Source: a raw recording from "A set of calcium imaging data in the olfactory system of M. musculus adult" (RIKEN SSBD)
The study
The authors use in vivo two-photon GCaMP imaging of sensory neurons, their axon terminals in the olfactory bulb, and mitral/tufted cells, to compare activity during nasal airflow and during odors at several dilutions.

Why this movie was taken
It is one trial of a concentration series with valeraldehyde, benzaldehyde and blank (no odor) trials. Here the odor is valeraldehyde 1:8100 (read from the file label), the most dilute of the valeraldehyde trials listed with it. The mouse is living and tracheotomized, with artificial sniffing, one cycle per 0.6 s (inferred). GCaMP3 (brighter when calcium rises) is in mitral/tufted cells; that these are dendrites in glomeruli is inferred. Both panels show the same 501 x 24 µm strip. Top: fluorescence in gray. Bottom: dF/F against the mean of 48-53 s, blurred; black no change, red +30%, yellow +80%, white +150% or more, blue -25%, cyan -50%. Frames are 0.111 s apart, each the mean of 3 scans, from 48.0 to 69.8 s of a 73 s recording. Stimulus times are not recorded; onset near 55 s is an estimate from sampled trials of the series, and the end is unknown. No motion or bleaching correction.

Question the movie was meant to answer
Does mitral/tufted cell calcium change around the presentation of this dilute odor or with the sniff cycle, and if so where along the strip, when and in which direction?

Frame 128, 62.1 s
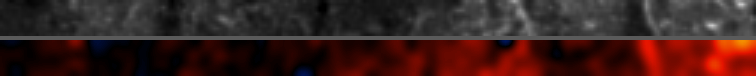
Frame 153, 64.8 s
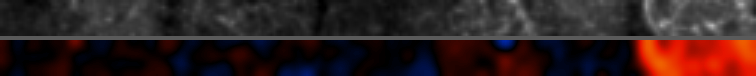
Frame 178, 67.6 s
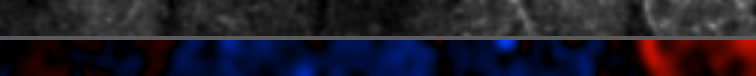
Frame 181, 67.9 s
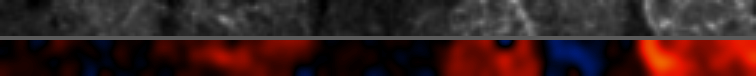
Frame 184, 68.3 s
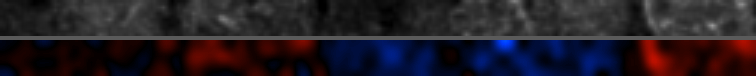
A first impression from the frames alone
The active sub-region inverts after the strong drive ends, then the odor-period pattern partly returns. Seen in frames: during odor the close-ups show the lower border-side part of the glomerulus as its strongest or near-strongest region (55.2 s, 58.0-61.1 s). At 62.1-62.3 s this part is among the weakest, while foci and a thin arched process toward the strip's end stay high. By 64.2 s and through 67.3 s the border-side part is again the hottest and the other foci no longer dominate. A fixed shift or one slow clearance would not reverse the ranking twice. Inference: sub-compartments, perhaps tufts of different mitral and tufted cells, differ in recovery. The most driven part may be briefly inhibited or adapted and then driven again by leftover odor, while the other foci only clear calcium slowly.

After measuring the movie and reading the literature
Parts of one glomerulus switch off differently
In one recording, when the smell apparently stops, most of a ball of nerve-cell branches in the mouse smell center dims within a second and then partly brightens again with each artificial sniff, while a few bright spots and a thin branch fade more slowly.

A glomerulus is where sensory axons meet the dendritic tufts of several sister mitral and tufted cells. The first reader saw its pattern of activity invert after the odor and then partly return. The limits come first: this is one glomerulus in one trial, the odor-off time is not recorded, the other movies show the inversion in 0 of 4, and nothing here can separate firing from calcium clearance.

The first inversion is real. During valeraldehyde everything was at dF/F 2.3-3.5. From about 61.2 s most of the glomerulus fell with a time constant near 0.3 s, while two bright foci fell with 1.1-1.2 s and stood at 0.95-1.03 when the border-side patch was at 0.30. A thin arched process stood out of the darkened surroundings from about 61 to 64 s. The dimmed tissue then brightened in sniff-locked pulses, the border-side patch from 0.30 to 0.60, while the foci declined. The patch nearly caught the foci but did not overtake them; only the rim did. So the ranking inverts once and then mostly equalizes.

With regions chosen without looking at the trough, 10 of 14 peaks were higher in the rebound (3 individually clear) and 4 lower (3 clear); among tiles 68 of 96 were higher. The map repeats between odd and even frames (r=0.97). Drift, focus change and display do not explain it.

That sub-regions recover differently is therefore seen. Why is untested. The proposal that the most driven part is specially adapted is not supported: the rebound is widespread and only weakly related to drive. I favor different processes with different offset dynamics, plus leftover odor re-driving the majority. Late signal is largest at 1:100, then 1:900, then here, but planes differ and the 1:8100 response during odor is unexpectedly the largest of the three. The main rival is slow clearance: the two slowest spots are also the two brightest. Against it, brightness does not predict decay across the glomerulus (rho about 0), and other bright spots decay in 0.3 s.

The source paper could not be found. The nearest paper opened reports fast-off tufted and slowly decaying mitral cells; another shows sister cells with different durations. What remains new is only that both time courses are seen side by side inside one glomerulus, once.

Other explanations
1. Slow calcium clearance or buffering in some structures without different firing: about 33%. For: F1 and F2 are the two brightest baseline peaks and the two slowest of 14; sniff modulation of the foci is shallow during odor too (0.046-0.059 of plateau, BL 0.068, LM 0.093), though saturation weakens that test. Against: across peaks and tiles baseline brightness does not predict tau (rho=0.01 and -0.02), the third and fourth brightest peaks (x665, x677) have tau 0.29 s, and the dim arch also stays lit. Not excluded.
2. Focus shift or brain movement at odor end: about 5%. In the rest of the strip the trough frames match the frames just before (r=0.964) and after (0.977) about as well as those match each other (0.971), so no special plane at 62 s.
3. Display, blur or normalization: about 3% for the core effect. Raw intensities show it: BL 206 to 70 to 87, F1 226 to 124 to 114, F2 233 to 131 to 109. It does account for the overstated border-side return.
4. Special adaptation or inhibition of the most driven border-side part: about 8%. LM, away from the border, behaves as BL does.

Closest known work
- Nearest opened: PMC4219419 (passages). Same: two-photon odor responses; tufted cells fast on/off, mitral cells heterogeneous, some with slow rise and slow decay. Differs: cell bodies, not processes in one glomerulus; no after-odor rebound in what I read.
- PMC6597857 (passages). Same: artificial inhalation; neurons of one glomerulus differ in peak time and duration; some mitral responses outlast sensory input. Differs: inhalation averages, not odor end.
- PMC5890244 (passages): sister mitral/tufted cells differ in timing; analysis restricted to the first sniff.
- PMC8059884 (passages): glutamate on tufts includes increases that return slowly after odor offset, per glomerulus.
- PMC3578271 (passages): juxtaglomerular OFF and post-inhibition rebound responses.
- PMC3610170 (passages): whole-glomerulus time courses.
- PMC5719977 (passages): mitral adaptation to background odor; it cites PMC3761593 on an odor afterimage, which was not available, is probably the closest on after-odor activity, and was not read.
Left as new: only the side-by-side view of both offset time courses inside one glomerulus, in one trial.

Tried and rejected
- Drift, focus, clipping, repeated frames as the cause: rejected for the core effect.
- Averaging or excerpting: each frame is the mean of 3 scans (0.111 s). It cannot make neighbouring pixels go opposite ways over seconds; it could blur taus near 0.3 s. The strip is 24 um tall and one plane, so the foci may be cross-sections of anything passing through. The gray panel was smoothed, enlarged and 8-bit encoded; raw scans were not available.
- Replication in other movies: 0 of 4.
- One-cell test by fast fluctuation correlation: F1-F2 0.42, arch-F2 0.28, arch-F1 0.14, BL-LM 0.69. Does not show that the slow structures are one cell.
- Sniff-phase difference in the rebound: about 40 degrees by Fourier, but peaks coincide within a frame; not claimed.
- Results against my reading: the two slowest peaks are the two brightest; F1's decline is not individually significant (z=-1.8) and has bumps; only 3 of 10 rises pass z>2; blank also rises by 0.2-0.3 dF/F during the odor time, so delivery or flow alone changes the signal.

